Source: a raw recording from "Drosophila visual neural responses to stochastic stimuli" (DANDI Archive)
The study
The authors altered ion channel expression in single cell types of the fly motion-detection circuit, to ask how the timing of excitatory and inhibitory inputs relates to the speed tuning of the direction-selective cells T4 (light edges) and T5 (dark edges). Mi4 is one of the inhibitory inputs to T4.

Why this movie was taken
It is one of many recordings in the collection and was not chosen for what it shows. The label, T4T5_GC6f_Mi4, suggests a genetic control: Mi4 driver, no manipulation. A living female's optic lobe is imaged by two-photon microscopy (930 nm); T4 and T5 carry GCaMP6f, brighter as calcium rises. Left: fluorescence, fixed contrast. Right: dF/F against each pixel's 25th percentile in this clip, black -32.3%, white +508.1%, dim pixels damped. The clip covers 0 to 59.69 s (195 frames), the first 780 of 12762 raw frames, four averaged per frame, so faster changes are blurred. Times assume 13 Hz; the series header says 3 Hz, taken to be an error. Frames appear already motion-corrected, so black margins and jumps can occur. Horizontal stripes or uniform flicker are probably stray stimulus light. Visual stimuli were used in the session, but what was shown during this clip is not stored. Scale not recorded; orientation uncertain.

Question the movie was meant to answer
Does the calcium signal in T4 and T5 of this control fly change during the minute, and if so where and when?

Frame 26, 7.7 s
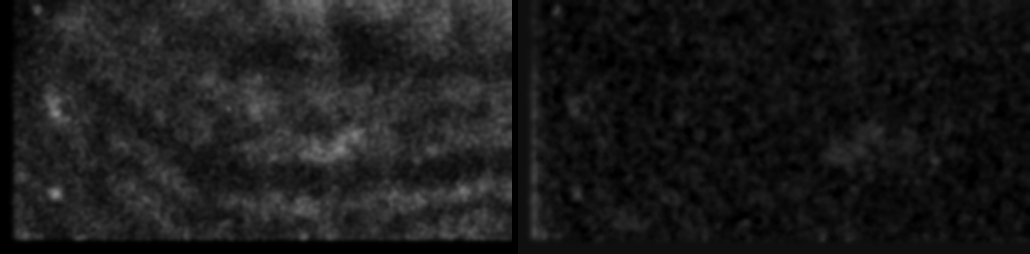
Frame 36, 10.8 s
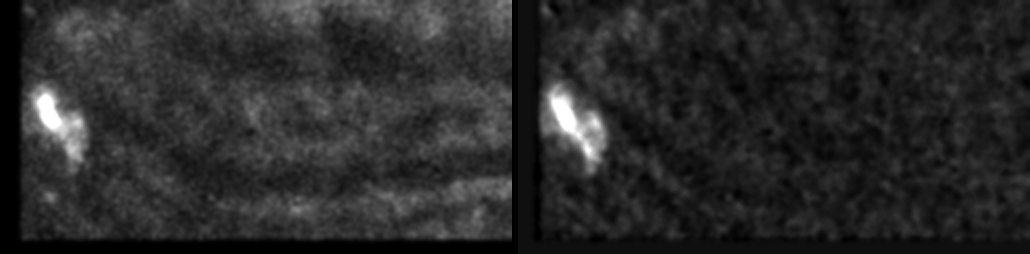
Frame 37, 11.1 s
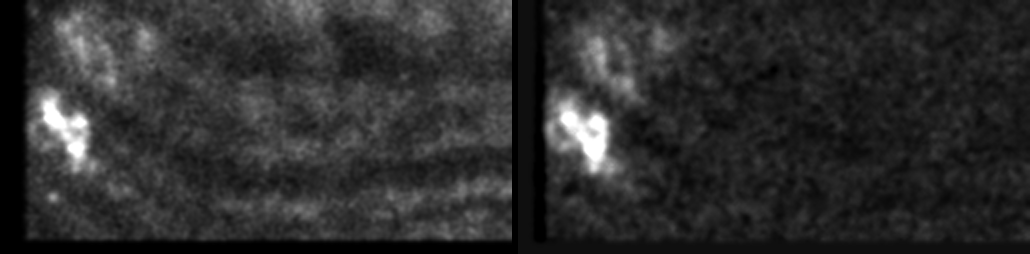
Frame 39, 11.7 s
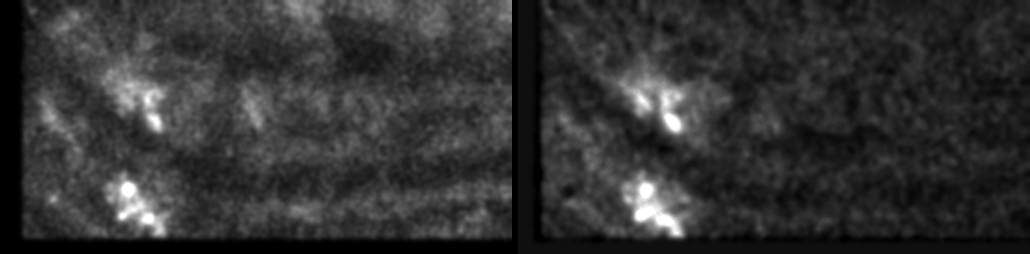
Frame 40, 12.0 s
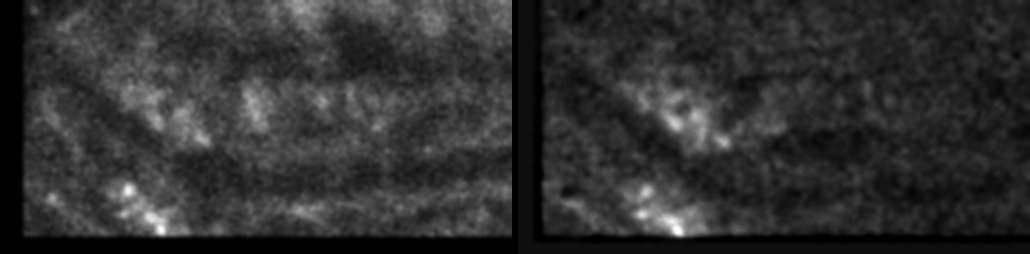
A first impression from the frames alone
The same middle-band site gives a weak, brief signal on one pass and about two seconds of near-saturation on the apparent repeat, while the far end repeats almost unchanged. Seen: the middle-band stretch active at 7.7-8.3 s (frames 26-28, modest dF/F) is close to the one that starts at 56.6 s (frame 185) and stays near the top of the scale from 56.9 to 58.8 s (frames 186-192). Each time the far-end process and lobe follow about 3 s later, at 10.8 s and 59.7 s, and both separations are 159 frames. The far-end response looks much the same on both passes, so a global change in gain, focus or excitation is unlikely. The spot on the straight stretch at 59.1-59.7 s also has no counterpart before the first wave. Inference: if the stimulus repeated, a few T4/T5 cells changed their response greatly from one pass to the next, or added spontaneous or state-dependent activity. The duration also exceeds that of groups in the waves, which lose most signal within about 0.6 s of their peak. The first pass may have followed a different display history at the start of the recording.

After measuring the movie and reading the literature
One motion-cell patch changed between two similar sweeps
In one fly, when what was probably the same moving light edge came back about 49 seconds later, one patch of motion-sensing cells responded about nine times more strongly and for two seconds, while another patch reached the same brightness as before; the cause is unknown, and none of four other flies showed a comparable change.

T4 and T5 cells signal local motion. In this control fly, calcium waves cross the field as light and dark edges apparently sweep the display. The first reader noted one patch that was weak early on and very bright about 49 s later, while the far end responded alike. What follows rests on one event in one fly, and the test that would settle it, the stimulus record, cannot be run.

The difference is there. The core reached 0.42 at most in frames 26-33 and at least 3.76 at frame 189, and stayed above half height for 2.14 s, against 0.6-0.7 s in its own other events. A few events elsewhere also lasted over 2 s. Of 93 strongly active blocks on pass 3, 38 had been nearly silent on pass 1, and 36 of those lie along the same stretch. The far lobe reached 2.88 and 2.76 with a matching pattern, though it also carried an extra early response on pass 3. Averaging, clipping and contrast could not produce this.

The edge was probably the same. Stray light rising through the tissue fits pass 1 better than pass 2 in 200 of 200 resamplings. The same preference holds in 4 of 5 movies and fails in one, rec_15982339. Stray light reports overall brightness, so a small added pattern could be missed.

Two of the reader's points need correcting. The late spot does have a counterpart, on pass 2. And the core fired to other edges, and once between edges at 53.5 s, so these cells are active in other ways and pass 1 is as odd as pass 3.

I first tied the event to brain movement, because the image shifted at frame 186. A direct test went against this: only 1 of 10 such shifts was followed by a core rise, and the rise began first. Structure beside the cluster hardly changed (0.89 against 0.91), which weakens a focus change without excluding it. The timing is also odd: the cluster led the far lobe, although a sweep in that direction should reach it afterwards. That fits an added drive from within the fly, or a different stimulus.

Best reading: local single-pass variability of unknown source (45%), then an unlogged stimulus difference (22%), focus (15%), self-motion (10%). None of four other flies showed a comparable change, three of them real tests. The source paper could not be read. Strong trial-to-trial variability, including failures, is known in optic glomeruli, where it is shared across areas. What remains new is its local form in T4/T5, seen once. Aligning all 12762 raw frames to the cycle would show which pass is the exception.

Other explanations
1. Different or additional local stimulus on pass 3 (about 22%). FOR: no stimulus record; the cluster's timing does not fit the sweep; stray light reads only overall brightness and could miss a small pattern. AGAINST: ramp and far-lobe pattern match pass 1; no other fly had a comparable gain at 56-59 s, though their fields of view differ.
2. Change of focal plane or tissue deformation (about 15%). FOR: lateral shift, leftover misregistration of 2-5 display px, oblique lines at lower left, footprint r of 0.40-0.58. AGAINST: structure just below the cluster, activity masked, matches the quiet template at 0.89 on pass 3 against 0.91 on pass 1 and 0.87-0.91 elsewhere; field-wide it is 0.78 against 0.82; the far lobe is equally bright. A small axial shift cannot be excluded.
3. Self-generated image motion of eye, head or brain (about 10%). FOR: the shift at frame 186; the left arm lit at 186 too. AGAINST: 1 of 10 shifts only; rise before the main shift.
4. Pass 1 atypical as the first edge after start-up (about 7%). FOR: passes 2 and 3, not 1, drive the straight stretch and an early far-end response. AGAINST: other flies show no general weakness on pass 1 (99.5th percentile dF/F, pass 1 vs 3: 0.33 vs 0.36, 1.30 vs 1.52, 0.46 vs 0.63, 1.15 vs 0.86).
5. Processing (about 1%). Averaging four frames cannot make a 7-frame plateau. Fixed contrast does not rescale between passes; clipping only lowers the ratio. Motion correction moves pixels by a few px and cannot brighten a group alone.

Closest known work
Nearest: PMC9651947 (opened, passages), optic glomeruli. Same: large trial-to-trial variability; some presentations of an effective stimulus give no response. Different: other visual cells, and a gain shared across areas and linked to walking; here one patch changed while the far lobe's peak did not. What is left as new is only a local, long, single-pass change in T4/T5, seen once.
PMC10103069 (opened, passages): retinal muscles shift receptive fields, and even small retinal saccades activate visual neurons. Same: self-motion can drive motion cells. Different: downstream cells, no T4/T5 event like this; our shift test does not support it.
PMC13211874 (opened, passages): T4/T5 imaging with ON and OFF edges in four directions, repeated if the fly moved. Same kind of stimulus; no single-pass event in the passages.
PMC8769539 (opened, passages): T4/T5 tuning maps, trial-averaged; no such event in the passages.
PMC3810598 (abstract only): octopamine enhances a fly motion cell; not a local patch.

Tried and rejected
Movement as the main cause, my first reading: lowered after 1 of 10 shifts and 1 of 4 core episodes coincided, with the rise starting first. Percentile of dark pixels as stimulus readout: too coarse, spoiled by black margins in rec_15982339; replaced by masked non-responsive dark pixels. Block comparison limited to frames 25-36: gave 51 changed blocks here but also 23 and 17 in two other flies through timing offsets; with frames 25-47, 38 here and 0 in the others. Applied margin alone as brain displacement: the residual has the opposite sign, so they were summed. Registration jumps of tens of display px near edge onsets in rec_15982339 show that a registration shift is not proof of fly movement. Global gain, bleaching and display scaling: do not fit a local change.

